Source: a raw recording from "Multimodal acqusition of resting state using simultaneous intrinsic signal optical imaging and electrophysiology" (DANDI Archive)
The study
The sensorimotor cortex of two anesthetized squirrel monkeys was recorded at rest with intrinsic signal optical imaging and, simultaneously, a 32-channel linear electrode array, over 35 sessions, so that spontaneous blood-related fluctuations can be compared with local neural activity.

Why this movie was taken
It is one session of that collection, not chosen for its content: adult male CS (15 years), somatosensory recording site, no stimulus. Left: still reference photo of the surface vessels, repeated in every frame. Right: label-free reflectance change at 630 nm; mid-gray is none, darker usually means more deoxygenated hemoglobin, brighter less, a slow, indirect sign of neural activity. Single cells are not resolved. Harsh black-and-white speckle is likely glare, the electrode or noise. The clip has 160 frames, 1 s apart (0 to 159 s), each averaging 2 raw frames taken at 2 per second; it is an excerpt (raw frames 925-1244 of 1810). The data were already processed by the authors, apparently filtered to slow fluctuations, then smoothed by 0.7 px; fixed contrast ±0.029%. No motion correction was added. Scale not recorded; the view may be rotated or mirrored. The electrode signal is not shown.

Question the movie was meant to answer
Does reflectance fluctuate spontaneously over the resting cortex and its vessels, and if so where, when and in what spatial pattern?

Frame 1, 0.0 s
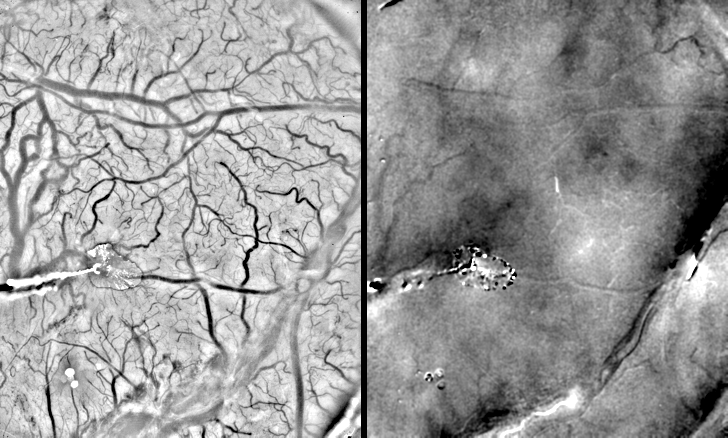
The exposed somatosensory cortex of an anesthetized squirrel monkey is a sheet of neurons, glia and capillaries fed and drained by the branching pial arteries and veins in the reference photo. Neurons and astrocytes signal to arteriolar smooth muscle and pericytes, so local activity alters both oxygen use and blood supply. At 630 nm deoxyhemoglobin absorbs much more than oxyhemoglobin, so tissue darkens when deoxygenated blood accumulates and brightens when fresh blood washes it out. With no stimulus, the experiment asks whether this balance drifts on its own, and whether the drift follows local neurons or vessel-wide rhythms such as vasomotion.

Oxygenation already appears uneven. A broad patch of cortex between the electrode and the large vessel band is brighter than its surroundings, consistent with less deoxyhemoglobin there, while cortex above the electrode and smaller patches farther off are darker. The patch extends across parenchyma and fine vessels, so it probably reflects a capillary-bed territory rather than one large vessel. Along the vessel band, strong dark and bright strips lie side by side; volume changes could contribute, but slight brain movement at these edges is as likely. One frame cannot show which differences are fluctuating.

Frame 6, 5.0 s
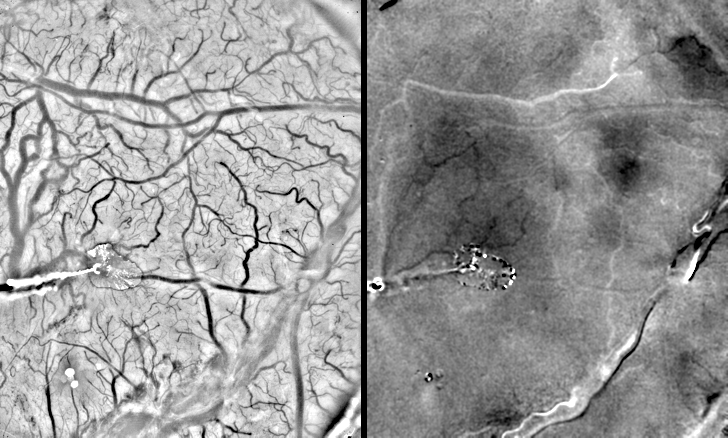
The resting cortex is redistributing blood oxygenation within seconds, and neighbouring territories change in opposite directions. The bright parenchymal patch fades to near neutral and a faint dark spot appears within it. The dark focus just above it consolidates and deepens, suggesting that deoxyhemoglobin is accumulating there. The very dark cortex beside the large vessel band largely clears, while the darkness above the electrode spreads up toward the pial trunk. These are relative shifts only: the average of the view hardly moves, so the authors' processing has probably removed any uniform, brain-wide swing, and in other imaging such removal creates false opposition between regions (PMC4923135).

The vessels show a separate pattern. The upper pial trunk brightens first along its thinner branch, and its thick end, still dark at first, follows within about 2 s. A short bright segment also moves down a second vessel, with darkening behind it. Such travel could be vasomotion: smooth muscle constricting or relaxing in sequence and changing local blood volume. If the trunk is an artery, as its pale tone hints, the change ran upstream, as conducted responses can. If it is a vein, better-oxygenated blood draining downstream is an alternative.

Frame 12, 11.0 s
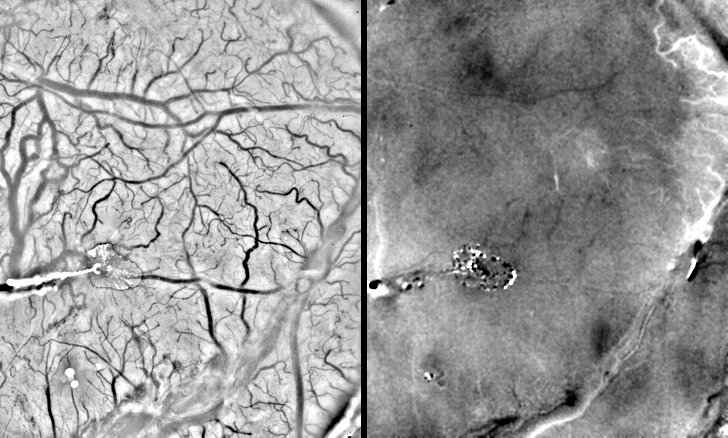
Oxygenated blood supply appears to be rising in the cortex along the upper end of the large vessel band. Brightening begins at the edge of view around 6-7 s, then spreads inward and strengthens through 10-11 s. It takes over the corner that was strongly dark at 5 s, so that tissue has reversed, not just recovered. Fine vessels there are brighter than the parenchyma between them, suggesting better-oxygenated blood in small veins, although arteriolar constriction would also lower absorption. The fairly sharp inner border suggests a shared supply territory, probably with relaxed feeding arterioles. Local neural activity could trigger this, but cannot be tested here.

Elsewhere, the dark focus below the trunk and the darkness above the electrode fade, while new dark foci form above the trunk and beside the lower vessel band. The upper trunk loses its brightness and its thinner branch turns faintly dark by 11 s. Six to seven seconds from brightest to faintly dark implies a swing slower than classic 0.1 Hz vasomotion, and the filtered data carry almost nothing faster than that, so such a rhythm could not show itself here; one swing cannot establish any rhythm.

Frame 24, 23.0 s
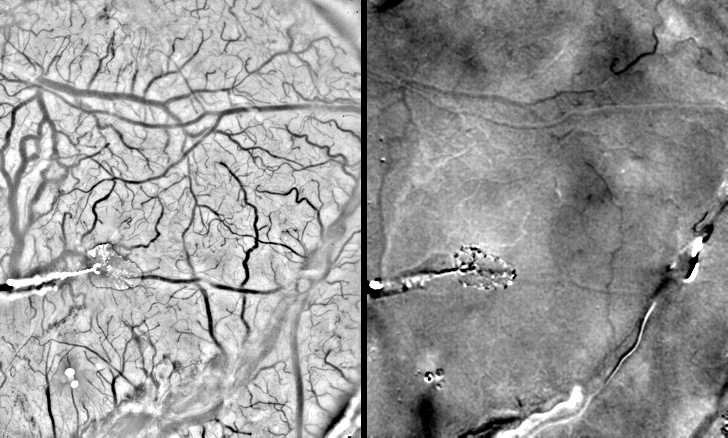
The cortex along the upper vessel band loses its oxygenation surplus: the brightening that peaked near 11 s fades toward the corner, while parenchyma between the electrode and pial trunk brightens. Beyond it, a darker territory emerges from 17 s with a sharp edge along a fine vessel. By 21-23 s, a vessel within it also darkens; it is among the darkest in the reference photo, so probably a vein. Tissue darkening before the vein fits deoxygenated blood draining from a capillary bed, although venous volume could also rise. Supply is probably falling behind oxygen use here, without showing whether neurons or arterioles drive it.

The thin upper branch darkens by 13 s as far as the point where a hooked side branch joins it. Beyond that junction, the outer stretch and the hook reverse from bright to dark only by 19-21 s, so the junction separates two vascular segments with different timing. The trunk-side stretch stays dark for over 10 s, a slow swing. The short bright segment now changes in place rather than travelling. A small shift of the whole surface around 23 s gives the trunk paired dark and bright edges, so its outline is not all blood signal.

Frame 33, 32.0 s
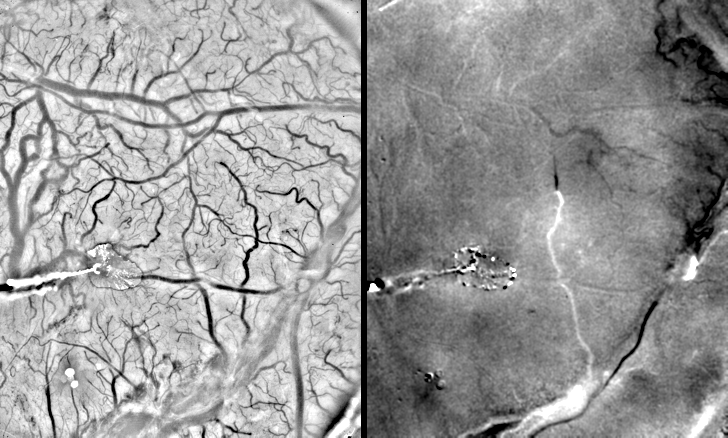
A small draining vessel is now filling with brighter, probably better-oxygenated blood. At 24 s only its short segment below the pial trunk differs from neutral; the stretch just below that segment brightens first, and within about 2 s the rest follows almost together, forming a continuous bright line to the large vessel band by 27-28 s, then strengthening. The lower part is very dark in the reference photo, so this is probably a vein receiving less deoxygenated blood. The formerly dark territory beside it clears at the same time, which supports that reading and makes arteriolar vasomotion less likely here. Only the upper stretch shows a clear delay, so an orderly traveling front is not established. The sharp dark-to-bright boundary at the upper end lies where a small side branch joins, so the two segments may receive different blood, or flow may divide there; local constriction is possible.

Meanwhile the cortex along the upper vessel band swings to deficit. Its fine vessels darken from 26-28 s and surrounding tissue follows strongly by 32 s, probably as venous deoxyhemoglobin accumulates. This cortex was bright at 11 s, so its supply-demand balance reverses over roughly 20 s.

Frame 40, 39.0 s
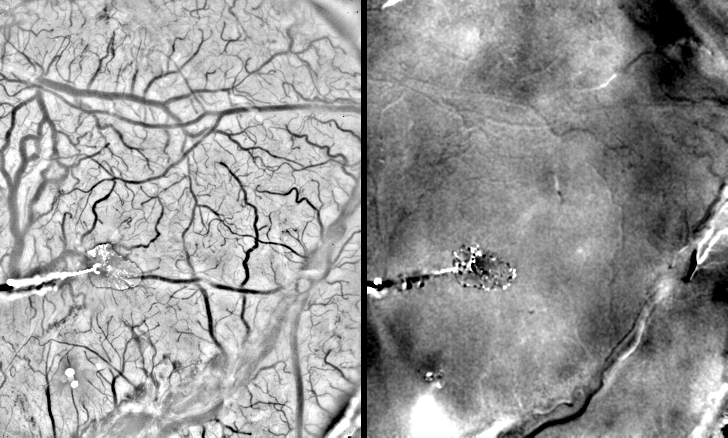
The small draining vein is losing its load of better-oxygenated blood. Its brightness is already slipping by 34 s. The stretch nearest its upper end is almost neutral by 36-37 s, while the rest of the vein fades nearly together, leaving faint remnants until about 38 s. The upper end leading fits washout by blood of ordinary oxygenation, but the rest shows no clear upstream-to-downstream order. At its upper end, the dark tip shrinks and by 39 s has turned bright, with a small dark spot just below. The boundary at the side branch can therefore reverse, perhaps because the mix of blood meeting there changes, a flow divide shifts, or the vessel changes diameter.

The deficit along the upper band also changes form. Dark fine vessels grow less distinct as broader parenchymal darkening spreads inward from 36 s, suggesting capillary-bed deoxygenation. Above the trunk, cortex divides into bright and dark patches, a bright patch grows near the lower band from 34 s, and cortex closer to that band begins to darken by 38-39 s. Such patchiness shows regional differences in supply or use, but because the view's average is held near zero, it cannot exclude a uniform change beneath them; neural origin remains untested.

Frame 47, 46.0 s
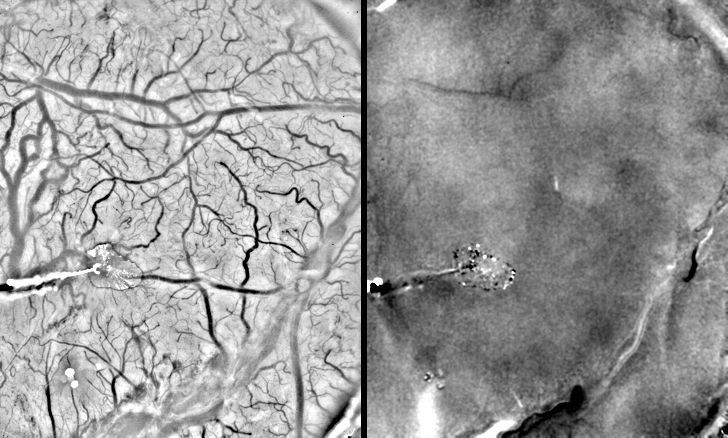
The oxygenation deficit along the upper vessel band is resolving. Its darkest corner weakens from 41 s and is almost gone by 45-46 s, with local brightening, so resupply has probably overtaken oxygen use. Fine dark vessels fade too, as expected if their deoxygenated blood is being cleared. Recovery is uneven: a small dark focus persists further in until 45-46 s, while the brighter inner cortex darkens toward the same level. The sharp boundary between them disappears by 44 s, so the territories converge. Beside the lower band, a separate focus runs the other way, deepening to its darkest around 42-43 s before it begins to pale, so deficits are not confined to the upper cortex.

Above the pial trunk, cortex is already dark; short branches joining the trunk darken around 42 s, then a thin line along the trunk becomes distinct by 44-46 s as the tissue patch fades. This order fits a draining vein carrying an unmixed stream, and shifts my earlier reading of the trunk away from artery, though constriction and filtering remain possible influences. The small vein's upper tip brightens until about 42-44 s, then fades in place, leaving its cause unresolved.

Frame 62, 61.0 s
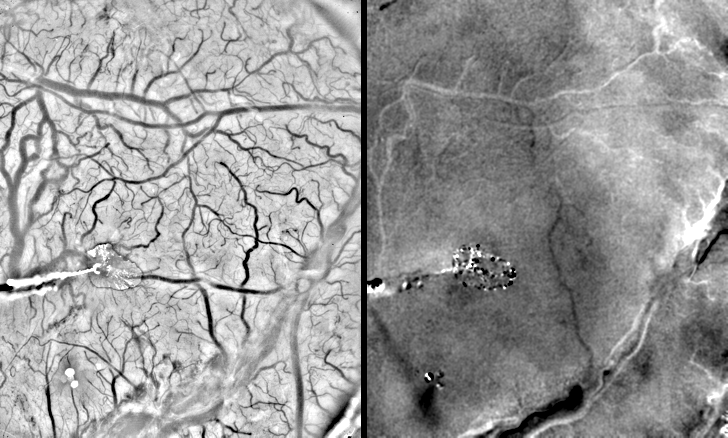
Oxygenated supply is surging again in the cortex between the pial trunk and the upper vessel band. The trunk's thin branch brightens from 48 s, strong brightening builds around its corner end by 54 s, and parenchyma follows inward until 61 s, when fine vessels and the band's upper end are bright too. The vessel leading the tissue could reflect an arteriolar change, or better-oxygenated venous blood from outside the view. The trunk's thick end and the vessel descending from it also brighten by 61 s, consistent with drainage, though timing along the trunk is uneven.

The small draining vein does the opposite. Its bright tip vanishes by 51 s, tissue beside it darkens by 54 s, and the vein darkens along its length by 58 s, staying dark at 61 s as that tissue begins clearing. Tissue preceding vein again supports drainage of deoxygenated blood.

Along the upper band, bright, dark, then bright states at about 11, 32-39 and 61 s suggest a swing of roughly 50 s, but barely one cycle is visible and the filter favours slow swings of this order.

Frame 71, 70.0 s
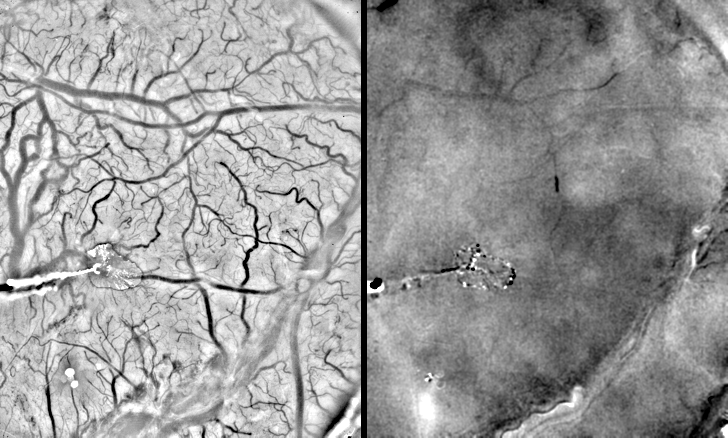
The oxygenated surge along the upper vessel band is ending. Its fine vessels fade from 64 s and are nearly neutral by 70 s, while cortex between electrode and trunk brightens, so the surplus is being redistributed rather than shared.

Drainage is less simple than I proposed. The small vein loses its darkness between 62 and 66 s, yet the tissue beside it does not keep clearing as I suggested at 61 s; it broadens into a sharp-edged dark territory by 68-70 s. A second probable vein, from electrode to large band, darkens at 64-68 s before most of that tissue, then fades. Vein and tissue can therefore uncouple, perhaps through changing flow or inflow from elsewhere. The small vein's upper tip turns abruptly dark by 66 s and stays so in place, favouring a local flow or diameter change.

Above the trunk, cortex, short branches and trunk darken over the same seconds, 66-70 s, so the earlier tissue-before-vessel order does not clearly repeat. Along the trunk itself, however, darkness starts in the thin branch and reaches the thick end about 2 s later, the direction a draining vein would show.

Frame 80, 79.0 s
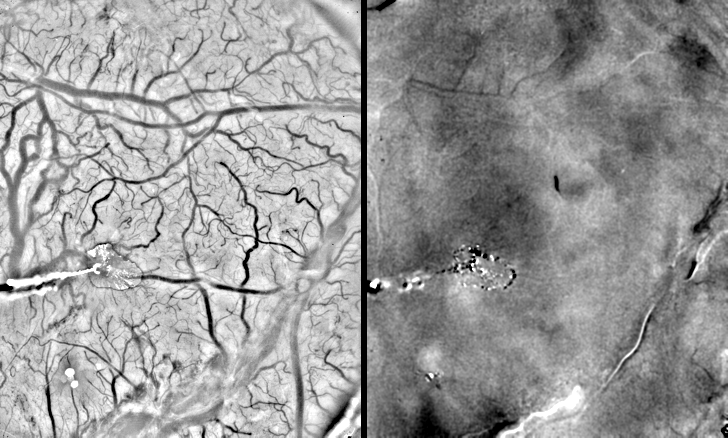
The cortex on either side of the small draining vein is trading oxygenation states. The bright parenchyma between electrode and trunk fades as the dark territory beside the vein clears, and by 74 s both are near neutral. The contrast then reverses: a deficit builds above the electrode from 76 s and deepens through 79 s, while most of the former dark territory turns moderately bright. Passing through neutral means each tissue changes in place, rather than one dark patch sliding across. Alternating arteriolar supply to neighbouring capillary beds is possible, as is local neural demand, but with the view's average held near zero, some opposition between regions is built in.

The vein's upper tip stays black throughout this reversal, so it does not simply report the surrounding tissue, which again favours a local flow or diameter change. Above the trunk, parenchymal darkness weakens while the trunk's thick part and short branches sharpen by 78-79 s, as delayed venous drainage would predict.

Near the upper corner, a dark focus grows from 74 s beside a brightening vessel segment. The deficit returning there is patchy, so the roughly 50 s swing remains unproven.

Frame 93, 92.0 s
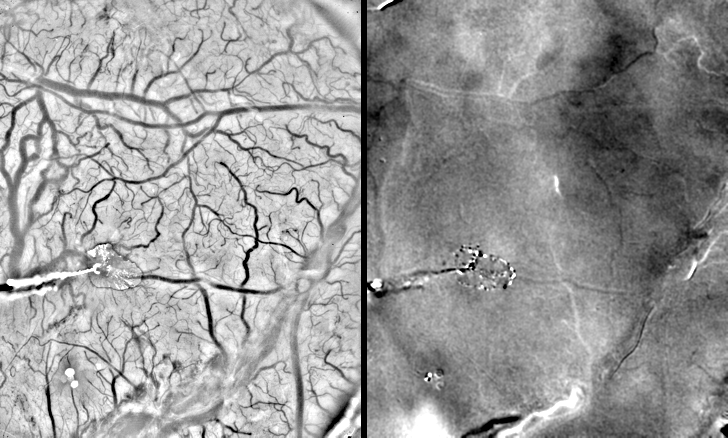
The two territories flanking the small draining vein trade oxygenation states again. The deficit above the electrode persists to 88 s, then clears, while a deficit in the cortex below the trunk's thin branch spreads toward the large band by 92 s. The contrast at 70 s thus broadly returns after about 22 s. Alternating supply could do this, although filtering and the removed average could shape both its timing and its opposition.

The small vein mostly follows its tissue. With bright parenchyma alongside, it brightens below its tip by 81-83 s, and its lower reach toward the band brightens by 90-92 s, a downstream delay that fits drainage. The very dark neighbouring vein brightens faintly, then darkens at 90-92 s as the deficit arrives. Above the trunk, however, the trunk and its branches brighten from 83-86 s, before most tissue there, so venous delay alone is insufficient.

Darkness extends along the thin branch from its hook toward the trunk over 86-92 s. The small vein's tip flips from black to bright around 83-84 s, uniformly across its width and without the paired edges that movement leaves, so a local flow, oxygenation or diameter change remains the better explanation.

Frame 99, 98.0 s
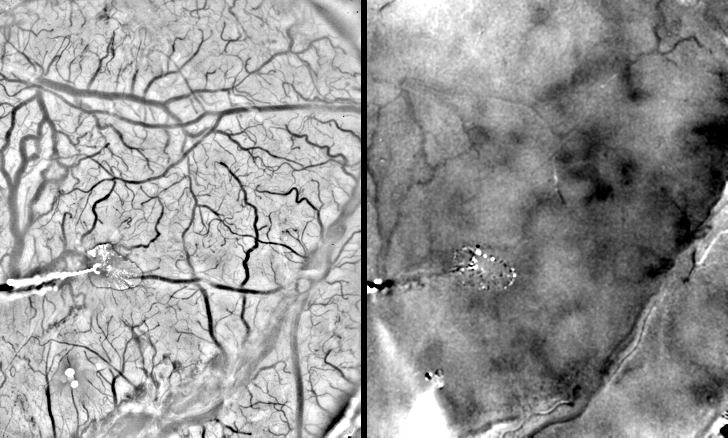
The oxygenation deficit is spreading beyond the cortex under the trunk's thin branch and breaking into local foci. Its smooth darkness becomes mottled from 95 s: compact dark patches deepen near the small vein's tip and along the inner edge of the large band, while tissue between them stays paler. These patches only partly follow visible vessels, so small capillary beds are probably drawing down oxygen unequally; local neural activity is a possible cause. Cortex around the small vein and below the electrode also darkens, so the two territories need not alternate as I proposed.

The small vein loses its brightness by 95-97 s as that tissue darkens, again fitting drainage. Vessels below the trunk's thick end turn dark by 95-98 s against milder tissue change, so venous inflow or extra blood volume is likely. Cortex above the trunk instead brightens strongly, suggesting supply exceeds demand there, although brightness here is relative to a view whose average is held near zero.

The vein's tip fades through neutral around 98 s, after the vein below it, so it again follows its own course. Local movement may still sharpen the large band's edges, but poorly explains the broad patches.

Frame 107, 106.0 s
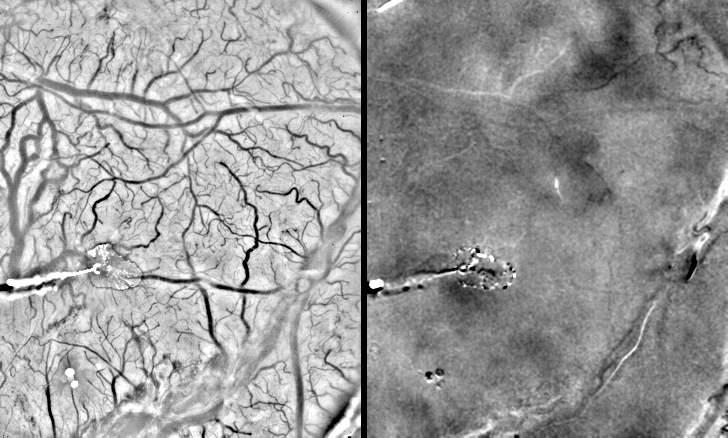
The widespread oxygenation deficit is resolving, probably because resupply now exceeds oxygen use. Dark foci below the thin branch and along the large band shrink from 101 s, and cortex between them turns mildly bright by 105-106 s. The last clear deficit there lies between the small vein's tip and the upper reach of the very dark neighbouring vein, which forms its sharp edge. That vein becomes faintly darker than the clearing tissue from 102-103 s.

Veins seem to carry away what the tissue held earlier. The thin branch sharpens as a dark line toward the trunk by 105-106 s while the patches beside it fade. Conversely, the trunk and one joining branch become thin bright lines just as the surplus in the cortex above them disappears. Both sequences fit delayed venous drainage.

Bright and dark regions shrink toward neutral together, leaving the view at its most even around 105-106 s. Because processing keeps the average near zero, each must balance the other, so this convergence cannot tell a shared influence from separate local ones. The vein tip turns bright in place, leaving its cause unresolved.

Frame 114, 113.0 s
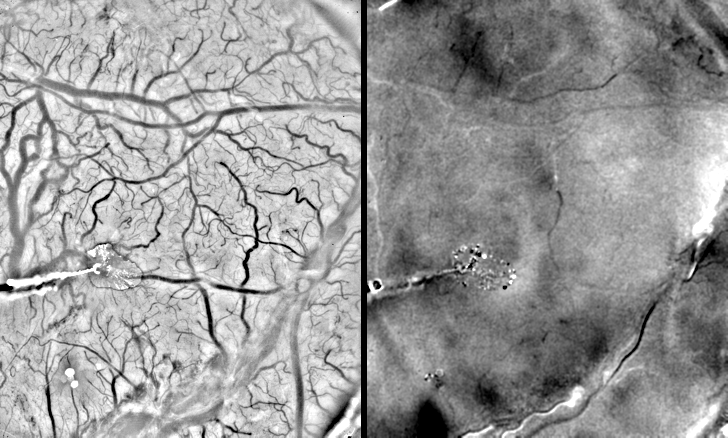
A third oxygenation surge is filling the cortex along the upper vessel band. Brightening starts at the edge of view by 107-108 s and strengthens inward through 110-112 s. It follows surges near 11 and 61 s, with deficits between, so a roughly 50 s supply rhythm is now better supported, though filtering could regularize it. Supply probably exceeds use there, while deficits build above the trunk and below the electrode, so the surge is regional.

The very dark neighbouring vein stays faintly dark until 110-111 s, after the tissue around it has mostly cleared, then fades, as late washout would predict. A dark focus beside the small vein's tip peaks around 110-111 s. The vein below the tip then darkens progressively downward, while a fine line above the tip brightens toward the trunk by 112-113 s. These opposite signals strengthen the flow-divide idea: deoxygenated blood probably drains one way and better-oxygenated blood the other. The lower band's sharp paired reversals may still be motion.

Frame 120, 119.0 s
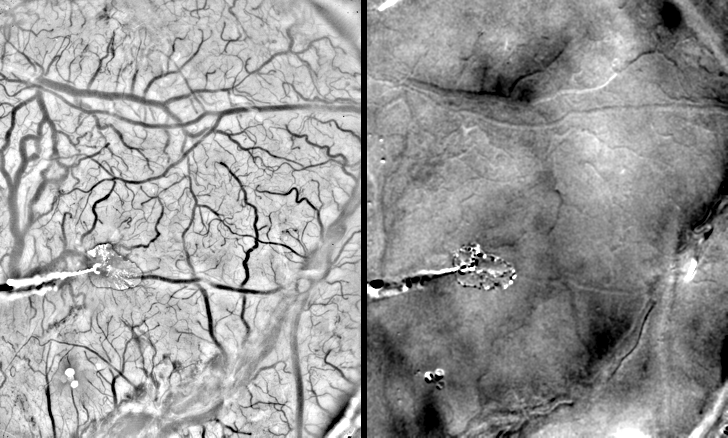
The third oxygenation surge along the upper vessel band collapses within about six seconds. Its brightness shrinks toward the edge of view from 114 s, is nearly neutral by 116-117 s, and gives way to darkening along the band by 118-119 s, so oxygen use has probably overtaken supply. The two earlier surges gave way to deficit more slowly, which weakens a regular 50 s rhythm. Oxygenation instead rises above the electrode and persists under the thin branch, while one of the deepest deficits so far forms beside the lower band, darkest around 118 s.

Above the trunk, the deficit contracts toward the vessels: tissue farther up is darkest at 110-112 s, tissue near the trunk at 116 s, and the short branches and trunk at about 118 s, as venous drainage would predict. A small surface shift, largest around 118 s, adds paired edges to the trunk.

The thin branch splits where the hooked side branch joins. Its stretch nearer the trunk brightens from 116 s beside bright cortex, while its outer stretch stays dark beside a growing deficit. Blood entering at that junction, or a flow divide there, could separate the two. The small vein's dark lower part and bright line above its tip fade together, compatible with, but not proof of, a flow divide.

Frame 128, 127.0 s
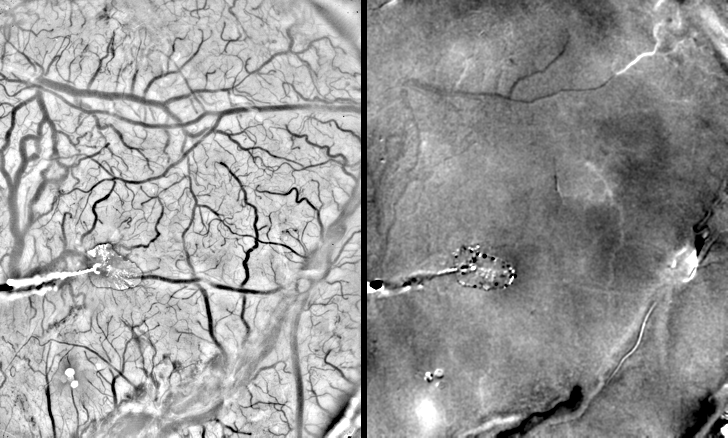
The cortex under the thin branch is losing its oxygenation surplus, and the very dark neighbouring vein appears to be carrying that surplus away. The surplus contracts by 122-124 s to a patch between this vein and the small vein's tip, as a deficit replaces it on the outer side. The very dark vein brightens inside the patch and in a short lower segment, and by 126-127 s it is a nearly continuous bright line through darker tissue. Delayed drainage fits this episode, though arteriolar inflow cannot be excluded.

The deficit beside the lower band clears by 122-124 s. The small vein's dark lower line outlasts it, then fades, as late washout predicts. Above the trunk, tissue likewise recovers while branch and trunk stay dark.

The thin branch swaps polarity: its outer stretch brightens from 122 s and its trunk-side stretch darkens by 126 s. The boundary does not travel because it sits where the hooked side branch joins. A fixed boundary is what a confluence predicts, so a tributary remains plausible; a flow divide at the same junction would look alike. Edge flips along the large band at 124-126 s may be local movement.

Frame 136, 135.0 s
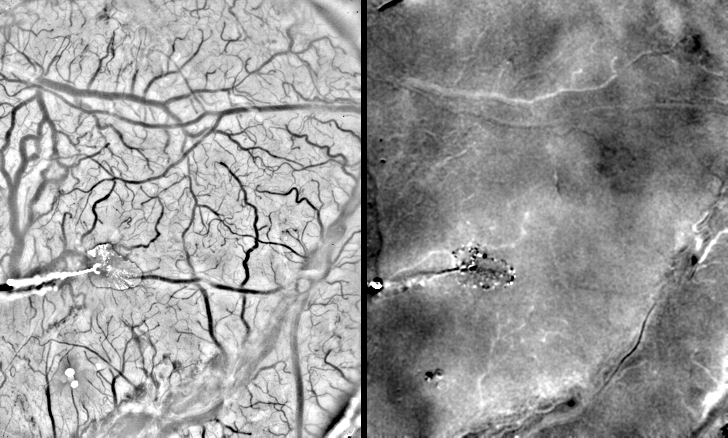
The oxygenation deficit in the cortex beneath the thin branch deepens sharply, then begins recovering. Its focus peaks around 130-132 s, when the surplus near the small vein's tip and the bright line along the very dark neighbouring vein are both nearly gone. By 134-135 s the focus has shrunk and paled, so resupply probably exceeds oxygen use again. A fine line from the focus toward the trunk darkens by 131 s and fades with it, consistent with drainage of deoxygenated blood. The trunk's other arm borders the deficit yet brightens faintly, so it probably carries blood from elsewhere.

Brightness leaves the thin branch's outer stretch and appears on its trunk side and along the trunk. It starts at about 130 s beyond the junction and reaches the trunk's thick end only 1-2 s later, standing out clearly there by 134-135 s. That brief delay is compatible with drainage of better-oxygenated blood, although nearby tissue brightens too and a conducted diameter change could travel as fast.

Below the electrode, a deficit deepens beside cortex whose fine vessels brighten by 134-135 s, again showing regional supply differences. The large band's edge reversals may still be motion.

